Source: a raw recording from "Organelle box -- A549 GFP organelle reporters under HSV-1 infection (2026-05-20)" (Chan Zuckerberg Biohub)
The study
Live A549 human lung adenocarcinoma cells, each well carrying one of eight GFP organelle markers, were left uninfected or given mCherry-tagged herpes simplex virus 1 (HSV-1) at MOI 3 and imaged on a spinning-disk confocal every 3 h.

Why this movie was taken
It is one of nine uninfected control fields of well D3, the comparison for 16 infected fields of well C3 with the same marker. It was not chosen for what it shows and may be uneventful. Top left: GFP-tagged COG8, a Golgi apparatus marker (maximum projection, possibly not the full cell depth). Top right: label-free phase reconstructed from brightfield, one plane. Bottom left: the viral mCherry channel, one plane; no virus was added to this well. Bottom right: Hoechst (DNA), one plane. There are 8 frames, at 0, 3, 6, 9, 12, 15, 18 and 21 h after virus was added to the infected wells; no clock is printed. Scale 0.349 µm per pixel. Fluorescence has fixed contrast and gamma 0.7, and bright parts can saturate. Bleaching, drift and focus are uncorrected. Cells can move, divide or detach unseen between frames; fields of one well may overlap and are not independent replicates.

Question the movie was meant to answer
Without virus, what do the COG8-labelled Golgi, the nuclei and the cell layer look like over 21 h, and does any of this change?

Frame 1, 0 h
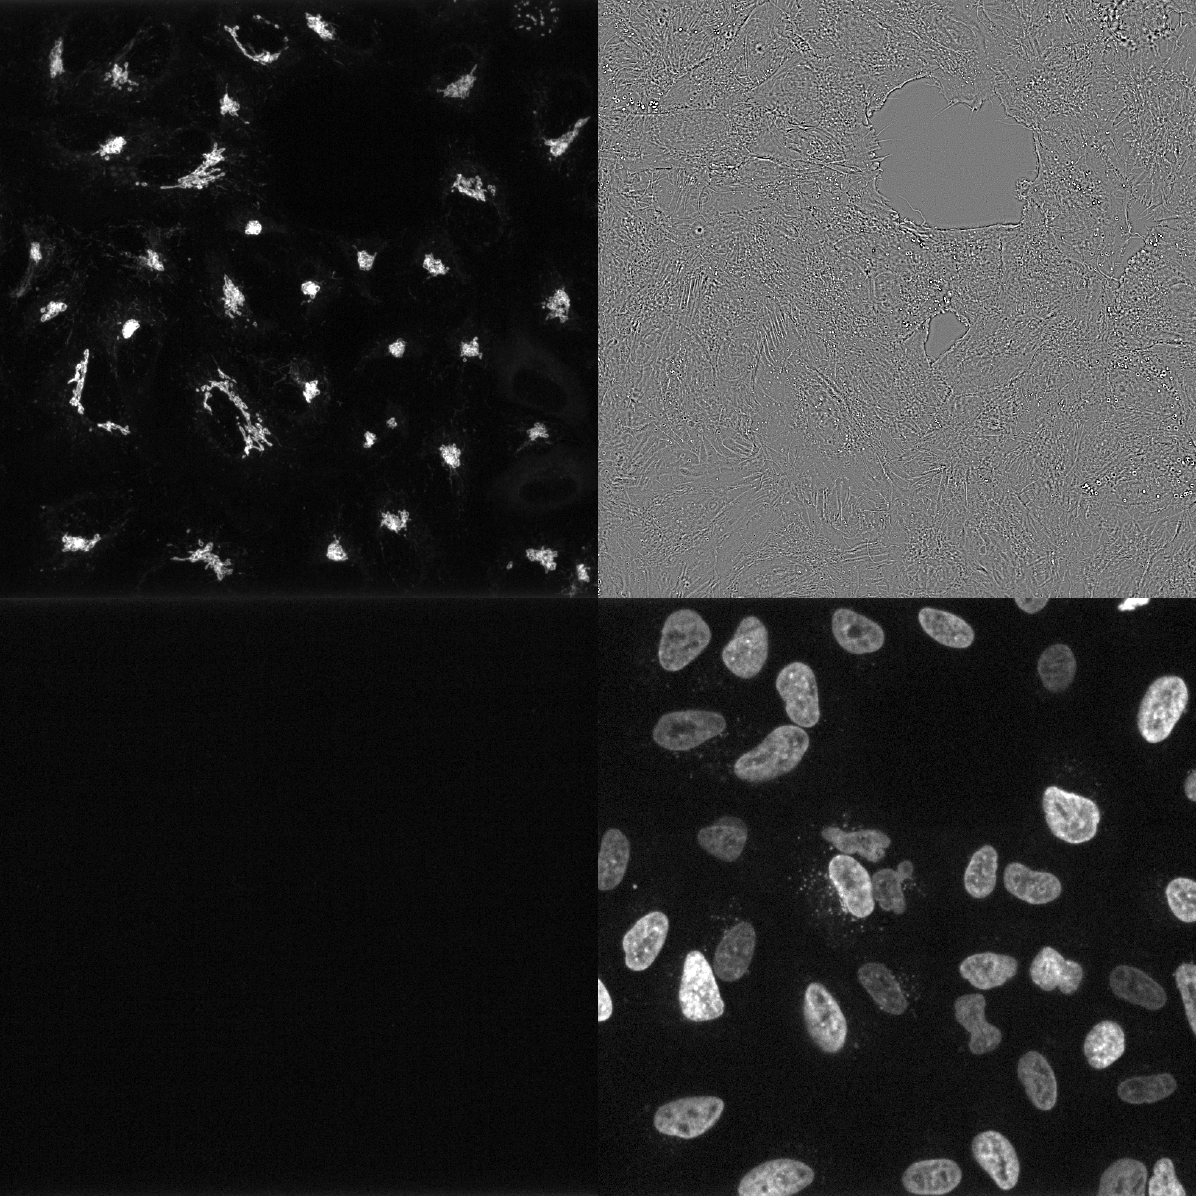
These A549 cells form a nearly confluent epithelial sheet, and each interphase cell gathers its Golgi stacks into a ribbon beside the nucleus. COG8 belongs to the conserved oligomeric Golgi complex, a peripheral tether that catches vesicles recycling Golgi enzymes between cisternae, so its GFP tag reports where those membranes sit. In other work, dynein and microtubules hold the ribbon near the centrosome, and HSV-1, which takes its envelope from Golgi-related and endosomal membranes, can disperse it. This uninfected field asks how much the Golgi changes without virus.

At 0 h the Golgi is intact in most cells: COG8 marks compact juxtanuclear clusters, with a few longer ribbons curving along nuclei. Two cells instead show only faint COG8 signal in the cytoplasm, perhaps because little of the tagged protein is on their Golgi membranes. At the upper edge, a cell with scattered COG8 puncta and dense, bright DNA is probably in mitosis, when the ribbon normally breaks up, though early death is possible. Most nuclei are smooth ovals, but several are lobed. Hoechst puncta around a few nuclei could be dye in lysosomes or cytoplasmic DNA. The sheet has one large and one small cell-free gap, and mCherry is at background, as expected without virus.

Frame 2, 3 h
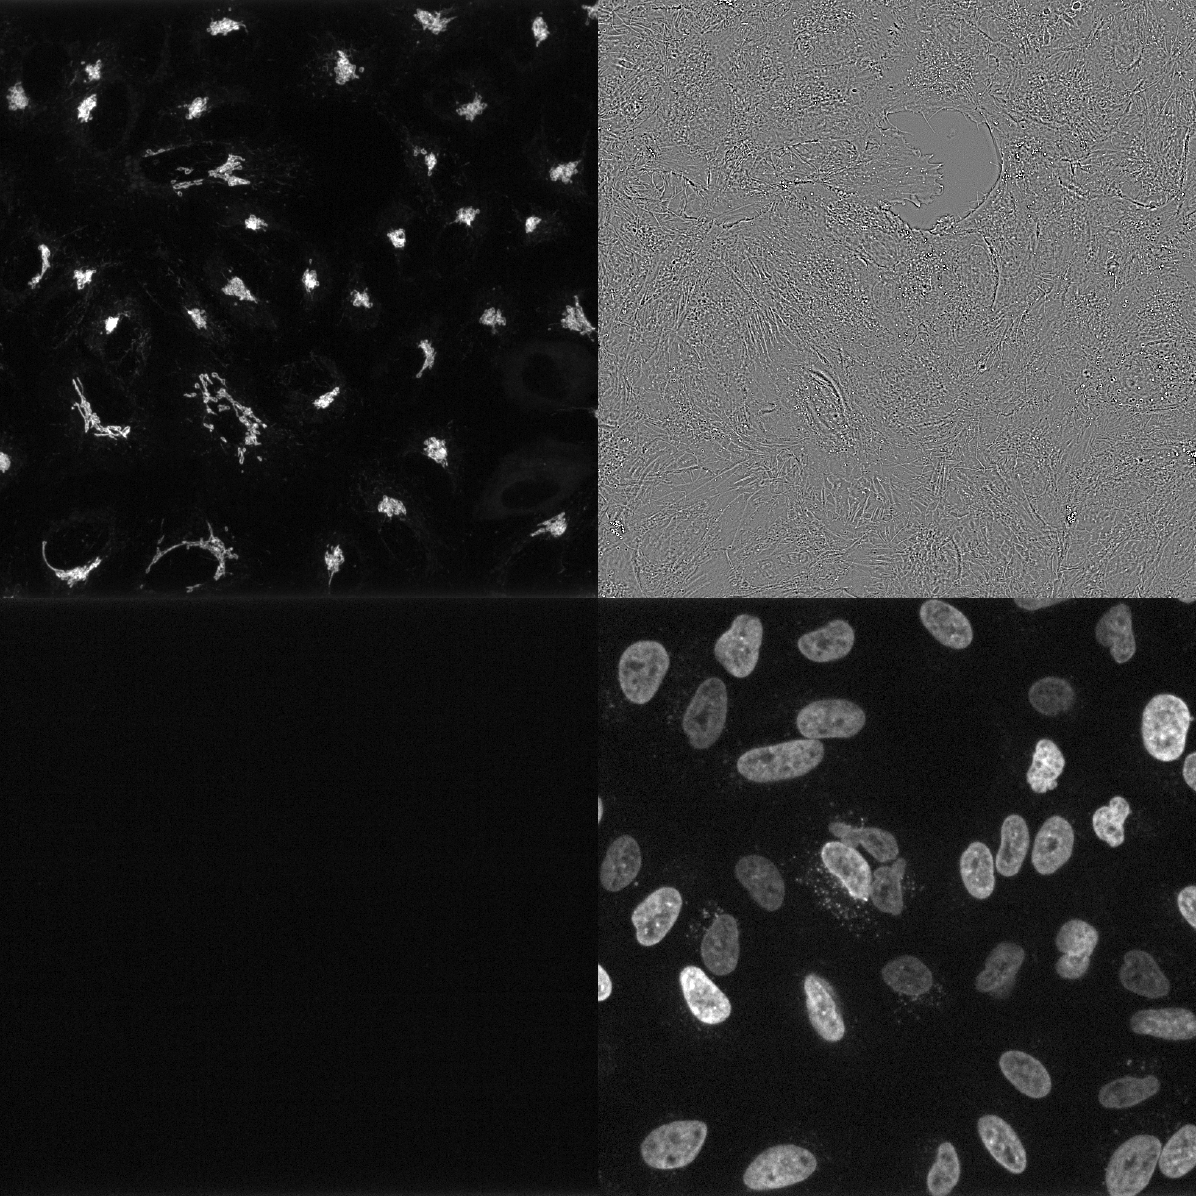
The sheet is healing its own gaps. The cell bordering the large space on one side has pushed a broad, ragged-edged lamella well into it, while the opposite margin is a smooth arc, perhaps under actin-cable tension, and the small gap has closed. The nearest large Golgi behind that lamella lies on the gap-facing side of its nucleus, as in other migrating cells, but it already did at 0 h.

Cells have probably also divided. Where one large, Hoechst-bright nucleus lay beside the gap, two smaller, lobed ones now sit, with compact COG8 clusters on their outer sides. At the upper edge, the dense-DNA cell is replaced by a lobed nucleus with a compact Golgi, which favours mitosis and ribbon reassembly over death, though 3 h spacing leaves identity uncertain.

Golgi shape changes without virus: two compact clusters have spread into crescents hugging their nuclei, while most others stay compact. The two COG8-faint cells remain faint, and mCherry stays at background.

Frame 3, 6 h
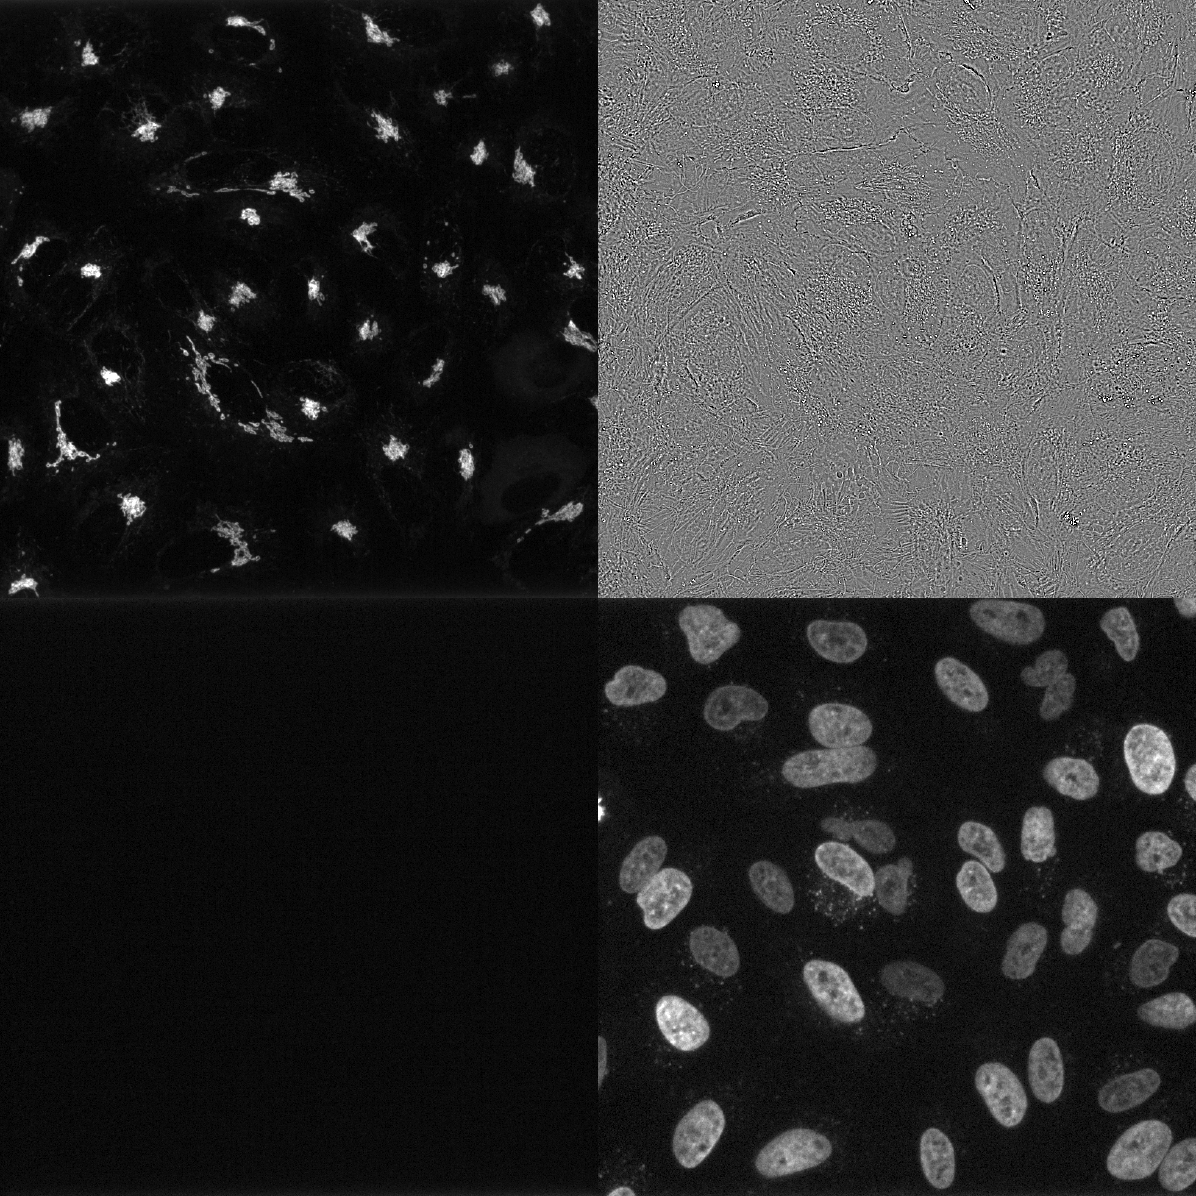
The sheet has finished healing its gap: the space still open at 3 h is now covered, and cell borders with thin lamellae run across its site. Spreading and migration probably did most of this. Behind the former lamella, the Golgi is drawn into a long ribbon beside its nucleus, with its bulk still toward the closed gap.

Cells divide as the gap closes. At the left edge of the field, a partly visible cell holds very bright, ragged chromatin, and its COG8 signal is a diffuse haze with a few puncta instead of a compact cluster, which fits mitosis with the Golgi dispersed. The likely daughters beside the gap have moved apart, and their nuclei are larger, smoother and less intensely stained. That fits chromatin decondensing and cells flattening in early G1, supporting the division reading. Nearby, two small, faint, touching nuclei lie near where one faint nucleus was, with a small COG8 cluster on either side. This may be another division, although a lobed nucleus is possible.

Golgi remodelling goes both ways: one compact cluster near the upper edge now arcs around its nucleus, while a lower crescent has gathered to one side. Cytoskeletal rearrangement is a plausible cause. COG8-faint cells persist, and mCherry stays at background.

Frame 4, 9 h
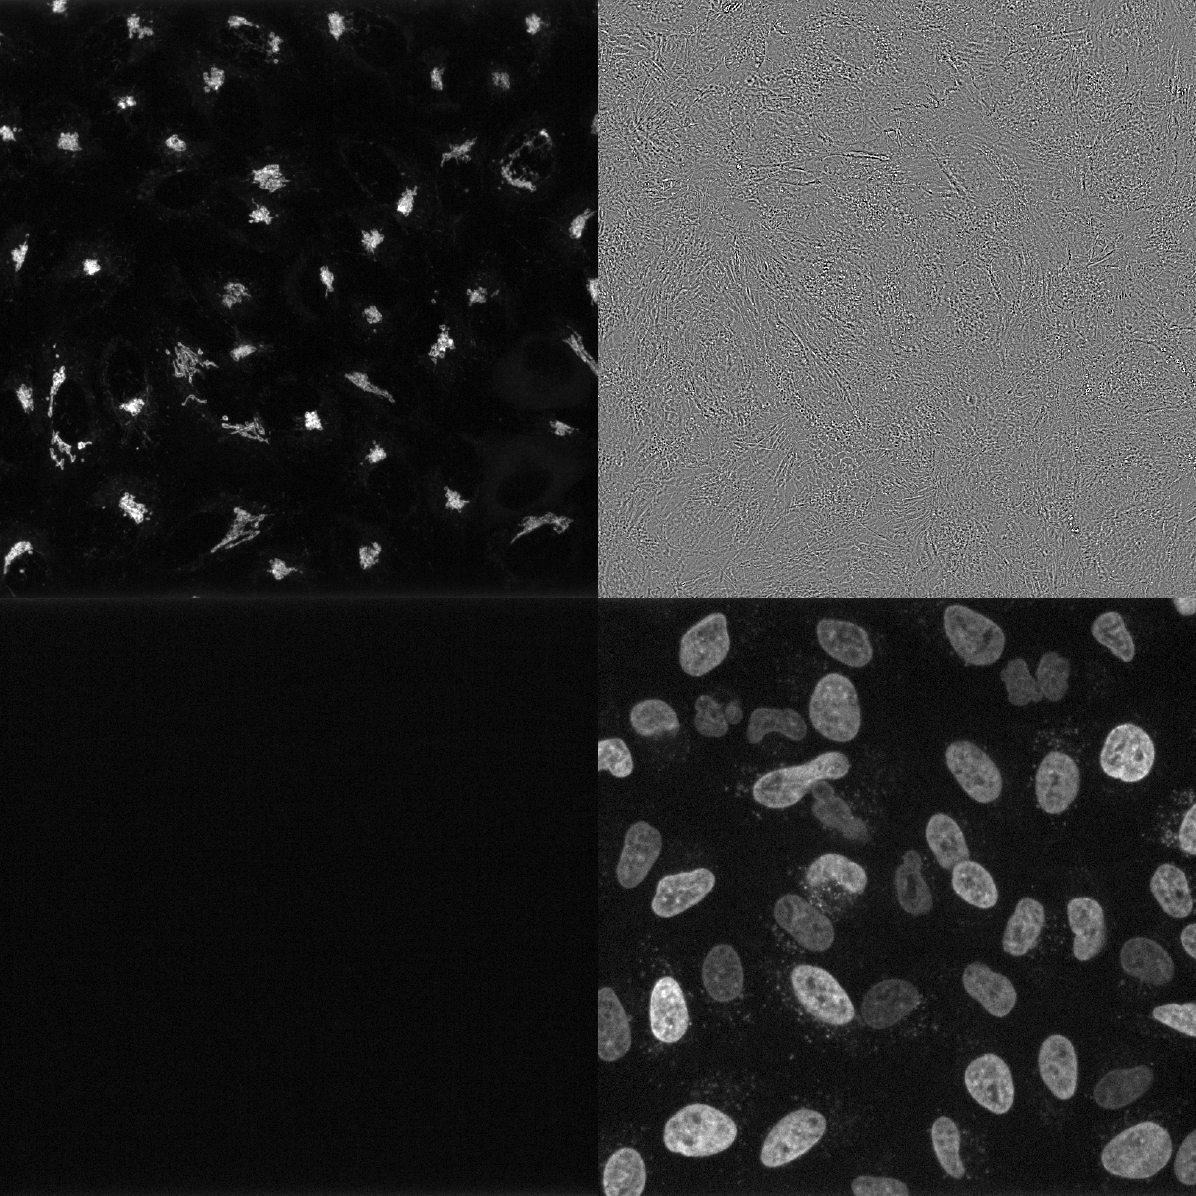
The closed sheet keeps proliferating. A cell near the upper side has almost certainly divided: one faint, bean-shaped nucleus with one large COG8 cluster is replaced by two lobed nuclei, each with a smaller compact cluster. Mitosis normally disperses and shares out the Golgi, so both daughters have probably rebuilt theirs. A small Hoechst-positive body beside one nucleus could be a micronucleus, or a nuclear lobe. The suspected pair from 6 h is now clearly two nuclei, strengthening the division reading.

Golgi remodelling continues. The long ribbon behind the closed gap has gathered at one end of its now-constricted nucleus, while another cell's ribbon has split into patches near opposite nuclear poles. Around a large, rounding, Hoechst-bright nucleus, a compact cluster has opened into a fragmented ring, possibly G2 unlinking before mitosis, though chromatin is not condensed. Another nucleus has become kidney-shaped, with COG8 and Hoechst puncta in its hollow, perhaps indented by centrosomal forces. COG8-faint cells persist; mCherry stays at background, so Golgi fragmentation alone cannot indicate infection.

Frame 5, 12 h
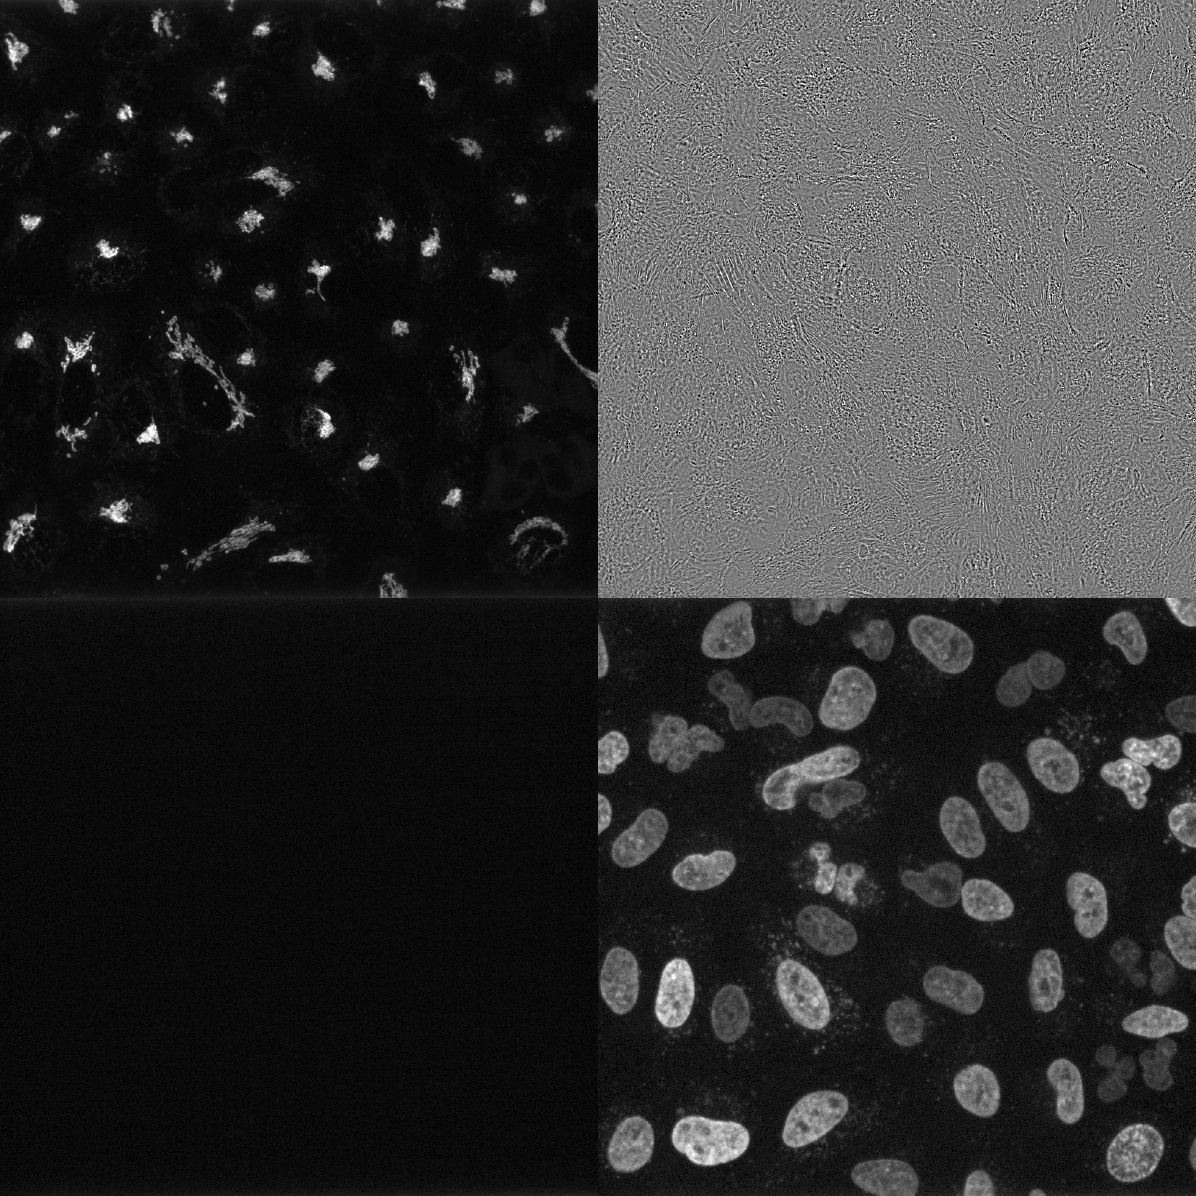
The sheet goes through a burst of divisions, taking the field from about 50 to about 60 nuclei in 3 h, and one of them bears out the earlier premitotic reading. The rounded, Hoechst-bright nucleus ringed by fragmented COG8 is now two lobed nuclei, with a small compact Golgi beside each, so both daughters have rebuilt it within 3 h. The kidney-shaped nucleus has also given way to two small lobed nuclei, with a COG8 cluster on either side and a cell border between them. Whether its indentation was an early step toward mitosis or just a hollow housing the Golgi cannot be told, since its chromatin was not condensed. A left-hand cell has probably divided too.

Both COG8-faint cells appear to have divided: each faint nucleus is replaced by a lobed pair, still within diffuse, weak COG8 signal. The daughters inherit the faint state, and the near-synchrony suggests, but does not prove, shared lineage.

The possible micronucleus is no longer separate, favouring a lobe. Elsewhere, Golgi patches now line one large nucleus as a long ribbon. A lower-right crescent has opened into an arc around a speckled nucleus, perhaps in late G2. mCherry stays at background.

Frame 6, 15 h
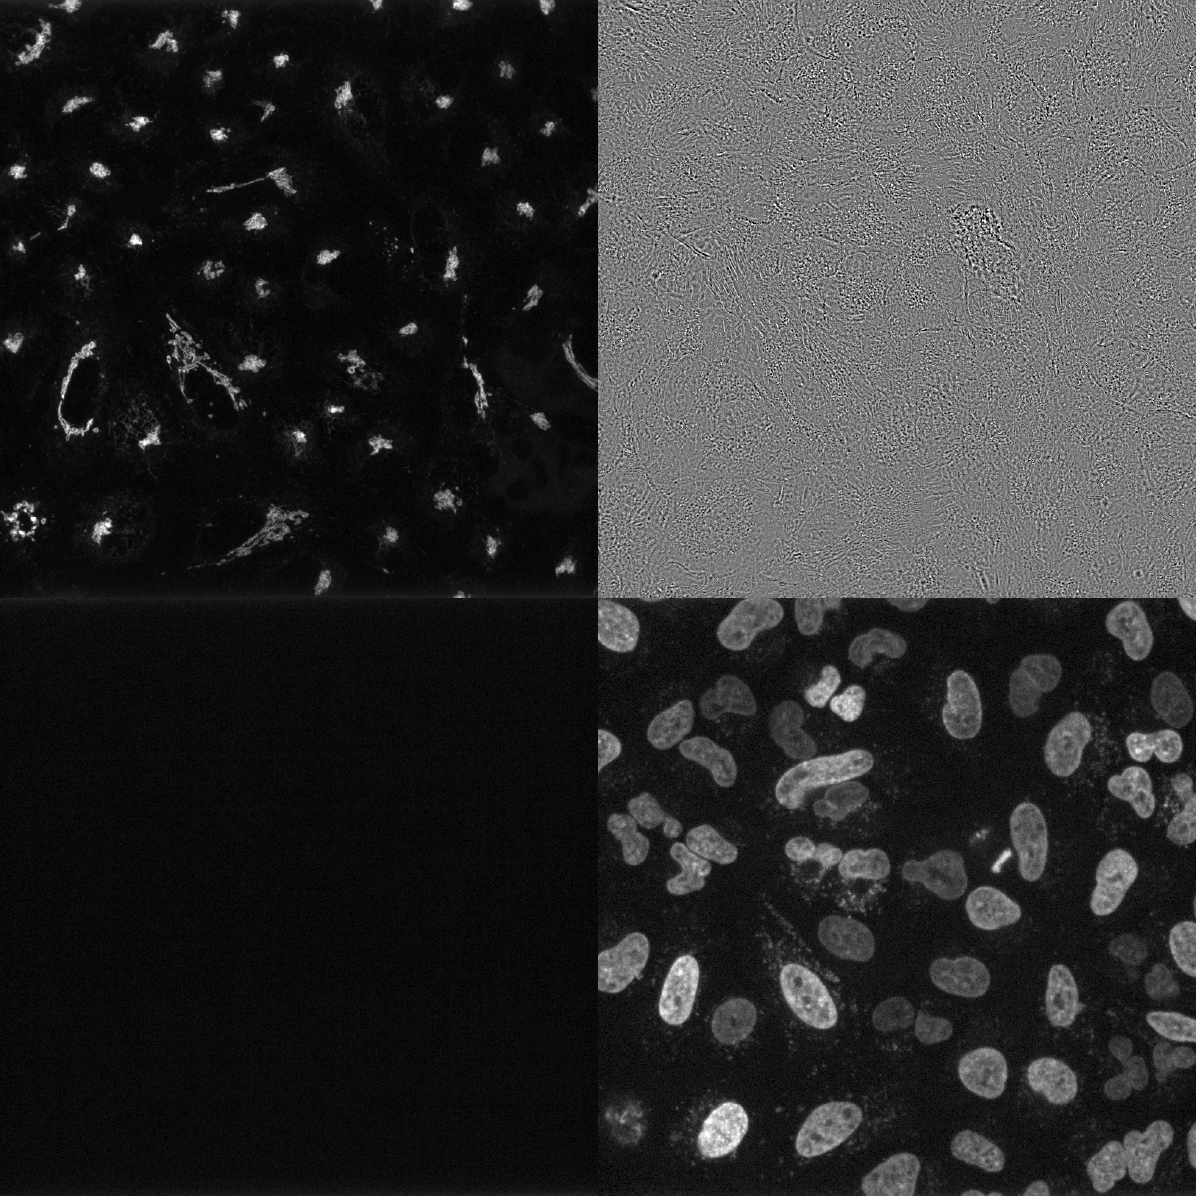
The sheet is still dividing, and this frame catches the Golgi mid-division. One cell has rounded up, its single nucleus replaced by a narrow, dense chromatin bar, and its compact COG8 cluster has dispersed into faint puncta. This could be metaphase, but the elongated cell and a faint Hoechst patch across from the bar suggest anaphase with the sister chromosomes out of plane.

The speckled nucleus at lower right is now two lobed nuclei with separate COG8 clusters, supporting late G2. Two left-hand cells, one near the upper edge and a faint-nucleus cell right of the lower large nuclei have also become pairs with small compact Golgi clusters. The earlier left-hand daughters have separated and smoothed. At lower left, COG8 forms a broken ring around a nucleus now blurred, probably lifted as its cell rounds for mitosis.

Fragmentation also reverses without division: the Golgi patches at opposite poles have joined into a near-continuous loop around one nucleus. mCherry stays at background.

